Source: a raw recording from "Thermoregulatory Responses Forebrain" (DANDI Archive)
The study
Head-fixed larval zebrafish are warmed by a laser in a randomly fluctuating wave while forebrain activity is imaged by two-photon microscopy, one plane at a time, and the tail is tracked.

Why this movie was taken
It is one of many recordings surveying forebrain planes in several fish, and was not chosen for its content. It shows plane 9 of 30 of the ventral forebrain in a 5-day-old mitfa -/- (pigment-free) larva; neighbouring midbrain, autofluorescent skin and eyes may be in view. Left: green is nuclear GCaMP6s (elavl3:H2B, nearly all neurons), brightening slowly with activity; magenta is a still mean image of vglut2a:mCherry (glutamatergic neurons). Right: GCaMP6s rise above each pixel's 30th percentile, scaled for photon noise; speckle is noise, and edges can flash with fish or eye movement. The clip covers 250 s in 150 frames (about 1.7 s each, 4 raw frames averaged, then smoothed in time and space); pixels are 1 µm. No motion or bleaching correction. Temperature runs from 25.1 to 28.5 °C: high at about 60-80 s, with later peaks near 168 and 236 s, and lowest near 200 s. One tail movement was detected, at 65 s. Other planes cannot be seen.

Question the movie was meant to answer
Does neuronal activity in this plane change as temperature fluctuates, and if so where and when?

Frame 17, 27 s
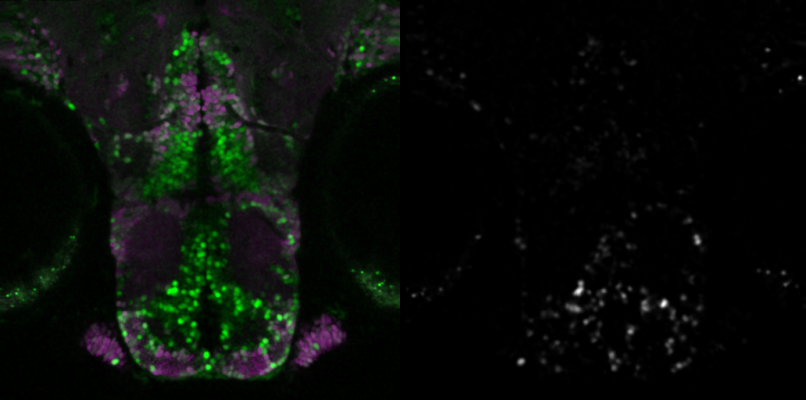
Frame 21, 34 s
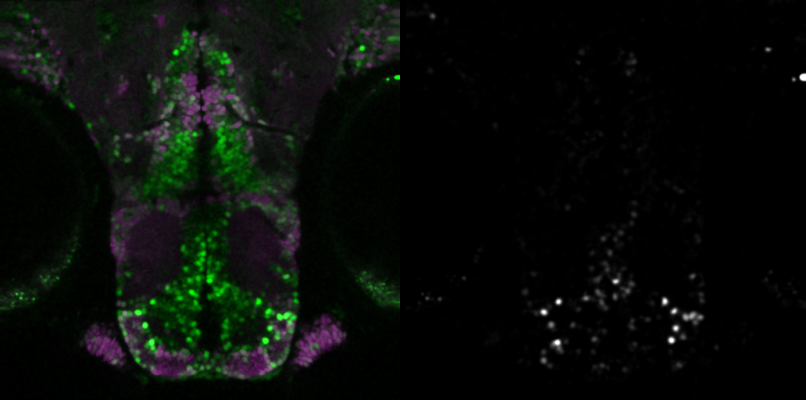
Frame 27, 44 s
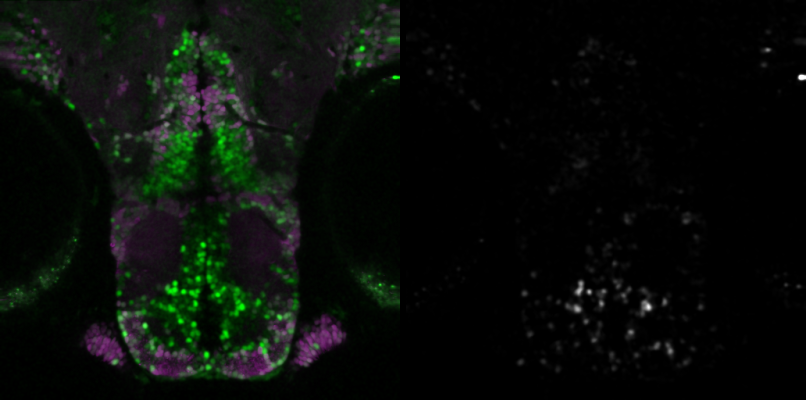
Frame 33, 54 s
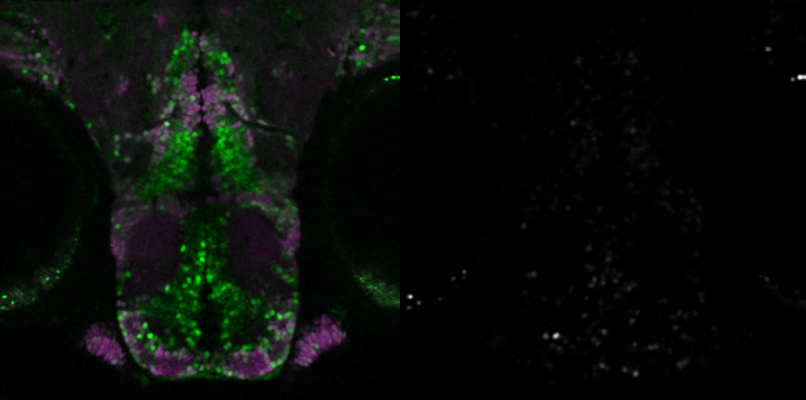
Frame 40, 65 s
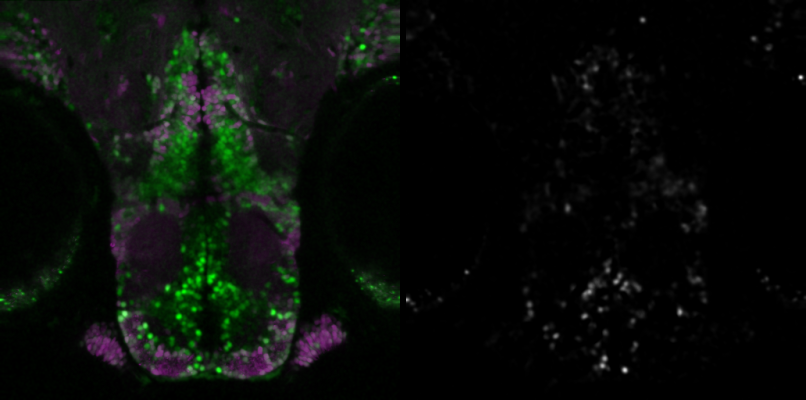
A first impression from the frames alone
One nasal neuron follows cooling more closely than the brain does. Seen: one epithelial nucleus brightens about threefold with the 27 s bout, returns with later inner-border bouts and is dark during rapid warming; the notes give a correlation of 0.86 with cooling rate. Established knowledge: mice have coolness-activated neurons in the Grueneberg ganglion at the nose tip. Inference: a larval nasal cell may sense cooling, or sense water movement or odour change driven by heating, and feed the bulb bouts. It is one cell, and slow nuclear GCaMP6s cannot show whether nose or bulb leads.

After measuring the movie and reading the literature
A larval fish nose cell tracks cooling
One cell nucleus in the nose of one young zebrafish brightened after 13 of 14 cooling episodes, but several brain cells did so equally well or better, it was not found in a second fish, and the paper behind the data already reports temperature-sensitive cells in that part of the nose.

The tests that would show a nasal cooling sensor cannot be run here: no neighbouring planes, isolated nose, flow control, ablation or marker, and the one other fish with visible epithelium shows no cooling cell (0 of 2 spots). What remains is one nucleus in one larva.

That nucleus is real. It lies at the medial edge of the left olfactory epithelium, amid mostly steady neighbours. Taking cooling episodes from the temperature record alone, 13 of 14 are followed by a peak in the cell, every one of its 13 peaks is so explained, and the miss is the weakest episode. Brightness changes over fivefold and follows cooling rate at 0.86 with about 6 s delay, plausible for slow nuclear GCaMP6s, and equally in each third of the clip. Other movies' temperature records reach only 0.38, and 3,000 surrogates never exceed 0.74. 

Could the imaging have made it? The image shifts slightly with cooling rate (-0.60), a point against the finding, but by at most 0.65 pixel; removing the shifts leaves 0.80. The rest of the epithelium is flat. Averaging four frames and smoothing blur timing but do not create the coupling; some peak pixels saturate, which understates it. Axial movement cannot be tested. The cell was picked because it stood out.

The first reader's title fails. Six of 454 measured nuclei match or beat it on the coarse lag grid, eight on the fine one. Nor does it lead: the averaged brain group rose earlier in all six bouts I chose from 13, while single nuclei were mixed (14 earlier, 4 equal, 5 later of 23). At 1.7 s per smoothed frame, order is unresolved, so the idea that the nose feeds the brain bouts is unsupported but not excluded.

The source paper (PMC10310322) names this dandiset, reports temperature-sensitive neurons in a medial zone of the olfactory epithelium, and cites mouse and frog nasal thermosensors. By its caption, Figure 6-figure supplement 1F plots them. It also describes forebrain cells for slow cooling. The mouse precedent was opened; the frog one only seen as a citation. What is left is the sign and rate-tuning of one cell.

I think it most likely belongs to the class the source reports (about 0.7). That it senses temperature itself, rather than heating-driven flow or odour change, or a signal from the brain, is untested.

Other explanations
1. Indirect nasal drive (about 0.17): heating changes convection, ciliary flow or odour supply. For: only a few cells respond, as an odour-tuned cell would. Against: graded, consistent following in 13 of 14 episodes, which does not exclude it. Not testable here.
2. Cell driven by the brain, such as a terminal-nerve-type cell (about 0.08): it sits at the edge nearest the brain, and the averaged brain group rises about 1 s earlier. Against: order is below frame resolution, and 9 of 23 individual nuclei are not earlier.
3. Focus, motion or thermal-brightness artefact (about 0.04). For: shifts track cooling rate (-0.60), and axial movement cannot be tested because the magenta is a still. Against: r=0.80 after removing shifts, flat neighbours, over fivefold change, and dependence on rate rather than temperature.
4. Chance selection (under 0.01 for the coupling): surrogates at most 0.74 in 3,000, mismatched temperatures at most 0.38, stable in all three thirds. It was nevertheless picked because it stood out.
5. The nose drives the brain's bouts: not supported, since the brain group is not later; not excluded with nuclear GCaMP and one plane.

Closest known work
Nearest, opened: PMC10310322, the source: same dataset, tissue and medial position, temperature-encoding units. Left as new: only the sign and rate-tuning of one cell (13 of 14 cooling episodes), which the passages read do not give.
PMC3856774 (opened): mouse Grueneberg ganglion neurons at the nose tip are cold-sensitive and chemosensory; a different organ and animal.
PMC3765683 (abstract only): receptor guanylyl cyclase-G proposed as their coolness sensor; no marker available here.
Schmid 2010 (PMC6632360, not in the open collection) and Kludt 2015 (frog; seen only as a citation): cited by the source. From memory, Kludt reports tadpole olfactory responses to small temperature drops; a lead, not checked.
PMC8270923 and PMC7393516 (opened): frog olfactory papers, no temperature responses in the passages found.

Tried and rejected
Absolute cold as the driver: best r 0.57 at lags of 0-1.7 s. Whole-epithelium effect: r=0.03 without the cell. Motion: shifts do track cooling rate (-0.60), but r stays 0.80 once they are removed. Wrong temperature record: at most 0.38. Left-right symmetry: only a weak right-side cell. Replication: 0 of 1 testable. Nose before brain: averaged order is the reverse, single nuclei mixed. Low-temperature gating: inconsistent across lags. The ten searches returned no other fish report; they match only titles and abstracts of open papers.

